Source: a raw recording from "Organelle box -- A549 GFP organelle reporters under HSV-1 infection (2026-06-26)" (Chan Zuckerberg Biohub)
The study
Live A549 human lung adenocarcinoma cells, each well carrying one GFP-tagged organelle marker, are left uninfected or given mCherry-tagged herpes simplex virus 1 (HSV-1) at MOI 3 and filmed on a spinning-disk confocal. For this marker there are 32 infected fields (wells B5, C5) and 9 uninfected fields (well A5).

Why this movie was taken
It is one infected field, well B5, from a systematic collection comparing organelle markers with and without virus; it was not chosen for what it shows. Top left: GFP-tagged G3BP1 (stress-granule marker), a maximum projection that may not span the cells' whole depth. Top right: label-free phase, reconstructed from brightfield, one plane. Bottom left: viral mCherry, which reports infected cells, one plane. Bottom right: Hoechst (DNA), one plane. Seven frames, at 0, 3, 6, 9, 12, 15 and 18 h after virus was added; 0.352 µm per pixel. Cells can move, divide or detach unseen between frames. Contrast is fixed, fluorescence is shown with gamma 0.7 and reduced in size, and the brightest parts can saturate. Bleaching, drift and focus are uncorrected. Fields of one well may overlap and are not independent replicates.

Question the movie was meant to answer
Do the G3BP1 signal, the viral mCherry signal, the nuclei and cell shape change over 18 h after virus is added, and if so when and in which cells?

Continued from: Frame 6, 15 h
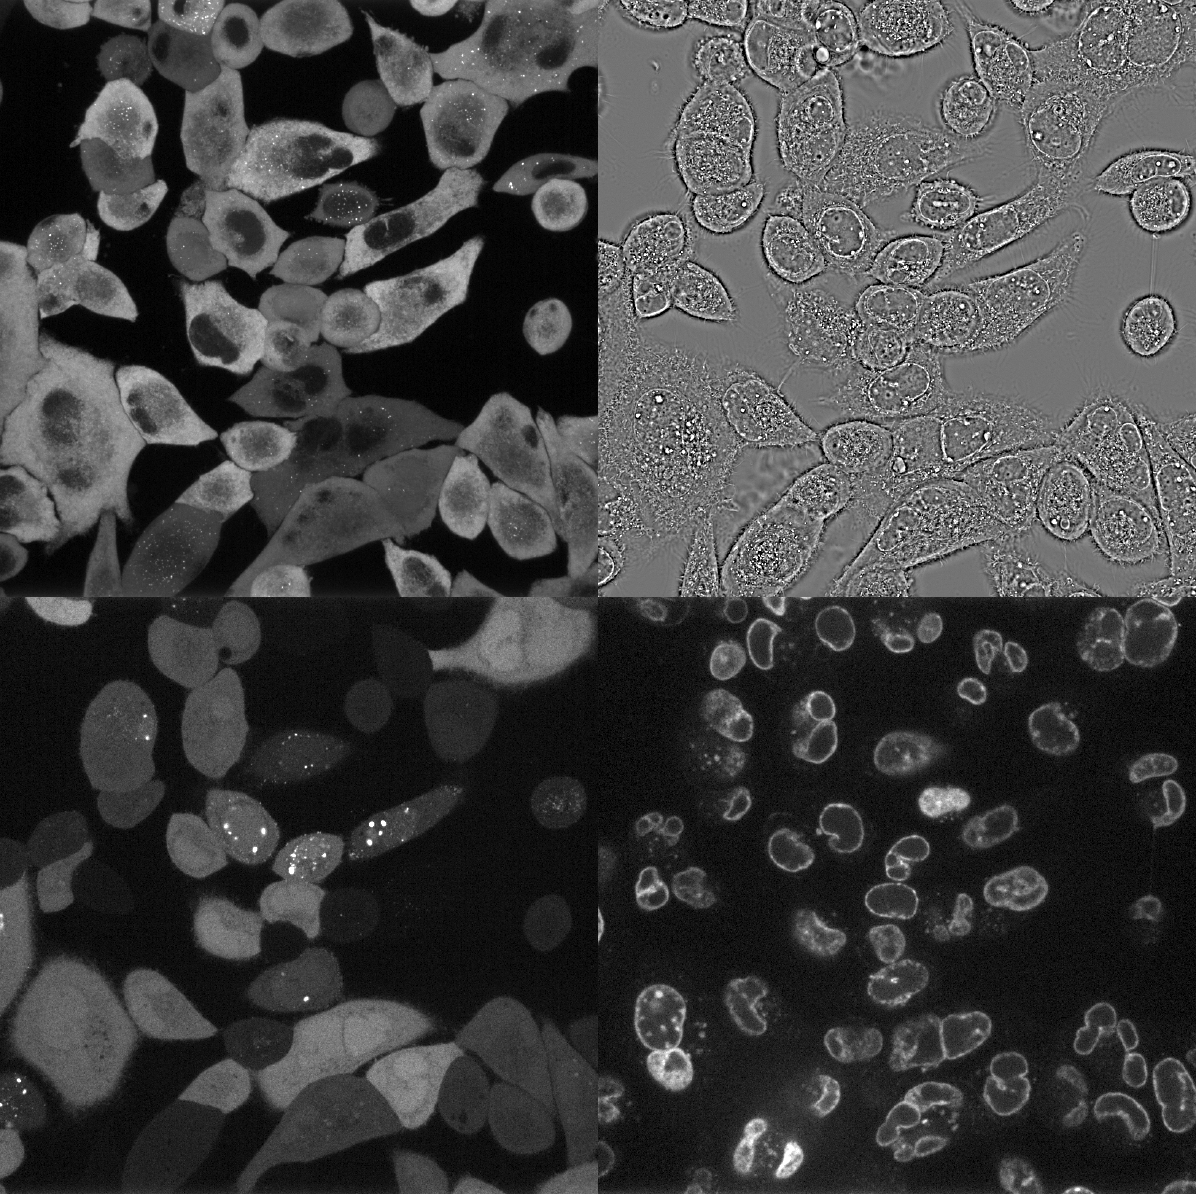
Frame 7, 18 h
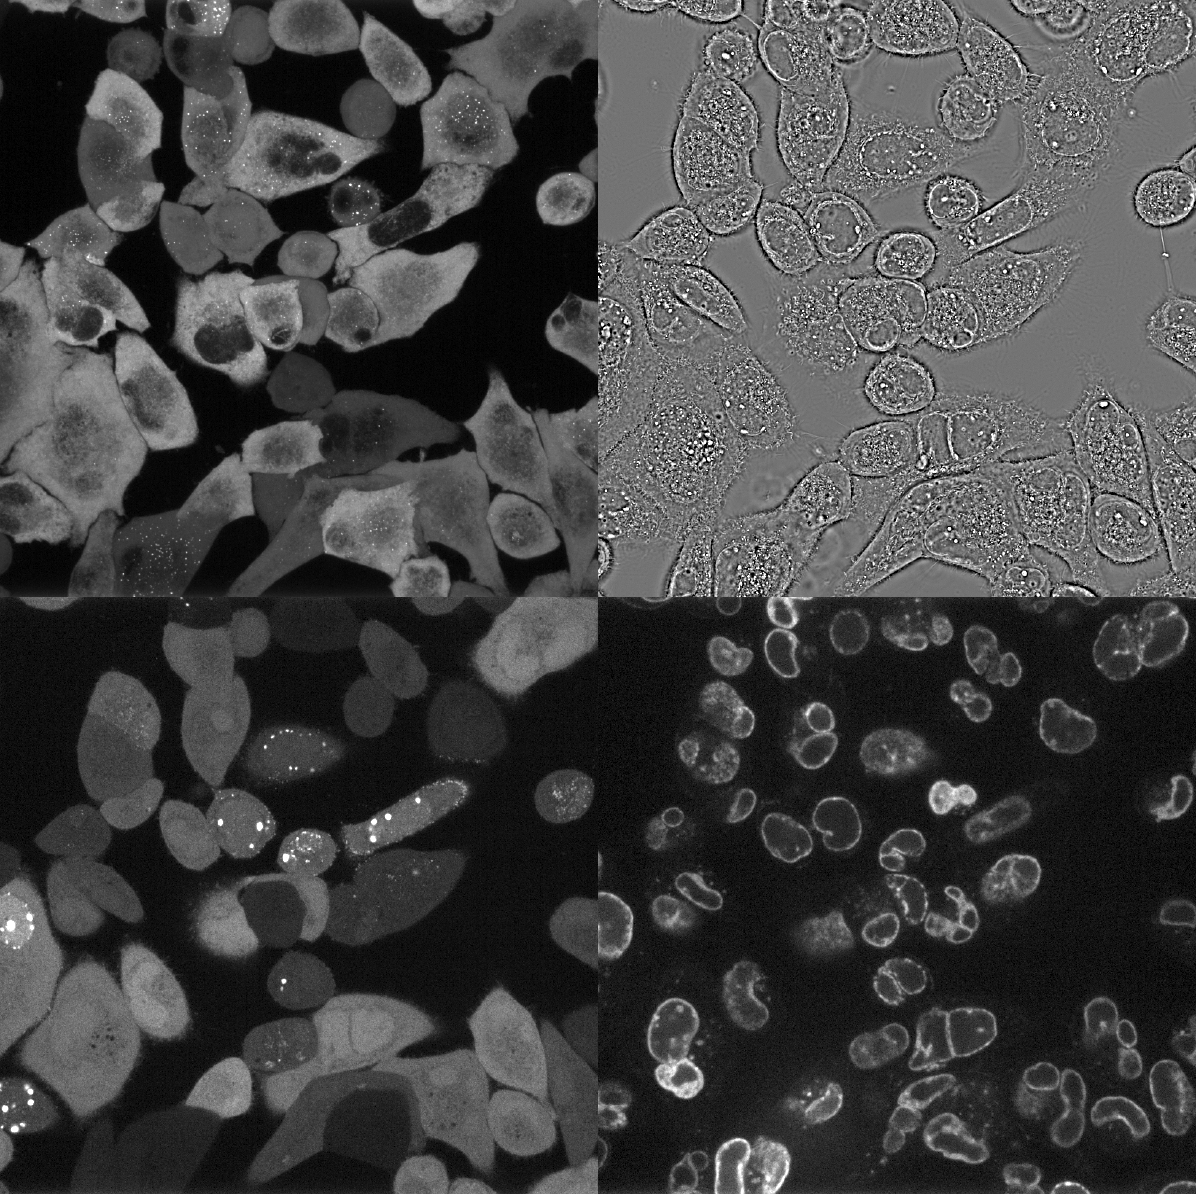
Infected cells are now deep in viral expression and diverging in late outcome. Almost every cell contains mCherry, with clear brightening in neighbours of the bilobed spindle cell, among them the probable triangular cell that had carried granules at 9 h; it is now bright and diffuse without strong granules. The cell with the large lobed nucleus has bigger mCherry puncta arranged around its nuclear edge and still holds small G3BP1 puncta. The spindle cell has gained fine mCherry puncta along its margin and tip, possibly capsids leaving the nucleus if a capsid protein is tagged.

Loss of G3BP1 exclusion from nuclei has become widespread. The first mCherry-positive cell, whose nucleus held only a quarter of the cytoplasmic signal at 15 h, is now even throughout and its cytoplasm has dimmed by about 40%. The very large cell has reached about two-thirds, although it remains spread. Nuclear import or barrier function may be failing, but overlying cytoplasm in the projection adds to the effect in rounded cells. The spindle cell still excludes G3BP1 strongly, while its cytoplasm looks vacuolated, so reporter level alone does not set this state.

Small G3BP1 puncta persist, now mostly in mCherry-positive cells, without becoming universal. The small granule-bearing, mCherry-negative cell has rounded and its bright nucleus is now deeply bilobed with a chromatin rim; the nuclear brightness dates from the start, so it is not evidence of death. Elsewhere cells remain spread, so there is no synchronous collapse.

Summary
HSV-1 delivers its DNA to the nucleus and redirects the cell toward making virus, while G3BP1 can condense with mRNA if the cell stalls translation. At 0 h these A549 cells were mostly spread, with diffuse cytoplasmic G3BP1 excluded from nuclei. By 3 h many had retracted, and by 6 to 9 h many were rounded and separated, including cells without detectable mCherry.

Viral mCherry appeared clearly in one cell at 6 h and faintly in about ten more, in about twenty at 9 h, thirty at 12 h, and nearly all by 15 to 18 h. Chromatin formed rims around dim interiors from 6 h, in about half of nuclei by 12 h and two-thirds by 18 h, probably because viral replication compartments displaced it. Bright mCherry puncta grew in a subset of cells, mostly over nuclei.

G3BP1 granules were clearest at 9 h, mainly in mCherry-negative cells. Some later faded, and small puncta persisted in a minority, by then mostly mCherry-positive. G3BP1 also lost its nuclear exclusion in many cells, and its typical intensity within cells fell by about a quarter. Several rounded cells spread again from 12 h, so late infection did not bring uniform collapse.

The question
Yes, all four features changed. Cell shape changed first (3 h), chromatin and mCherry by 6 h, and G3BP1 granules slightly at 6 h and more clearly at 9 h. mCherry spread through nearly all cells, the clearest result. Chromatin rims also occurred in cells with little or no mCherry, so the reporter probably lags infection. G3BP1 condensed in only a minority and did not simply track mCherry. Two uninfected fields examined had no mCherry, almost no rims, no widespread rounding, stable nuclear exclusion and G3BP1 intensity, and continuing mitoses, while two other infected fields repeated the mCherry, chromatin, rounding and G3BP1 changes. This ties them to infection rather than bleaching or culture time, though not to a particular viral protein. Three-hour gaps leave some identities uncertain. Lobed nuclei were present at 0 h.

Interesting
1. G3BP1 granules preceded detectable mCherry in two cells: one with a large lobed nucleus (about thirty strong granules at 9 h, eleven at 12 h, viral puncta from 15 h) and a triangular cell with three nuclei (granules at 9 h, none at 12 h, diffuse mCherry at 15 h, bright at 18 h). Viral countermeasures may dissolve an early stress response. Identity is fairly secure for the first and probable for the second; cause is uncertain, and some puncta could be RNase L-dependent bodies. Image every 10 minutes, stain phosphorylated eIF2α, PABPC1 and viral ICP4, and use PKR- and RNase L-knockout cells.

2. Bright mCherry stayed diffuse in the bilobed and very large cells through 18 h, while other cells built large puncta. The two patterns are clear, the meaning a guess: assembly may differ between cells, or a tagged capsid protein may aggregate, since VP26 fusions can form nuclear aggregates without capsids (PMC3432071). Identify the fusion, stain capsid and replication proteins, and use correlative electron microscopy.

3. G3BP1 lost nuclear exclusion progressively. In the very large cell, which stayed spread, the nuclear-to-cytoplasmic ratio rose from about 0.2 at 9 h to 0.6 at 18 h; two cells with mCherry puncta became even, by 15 h and by 18 h, each dimming by a third or more. A spindle cell with bright puncta kept full exclusion. Nuclear barrier failure or altered transport is possible; confidence is moderate because rounding and projection contribute. Use confocal stacks, a nuclear-import reporter and a membrane-impermeant dye.

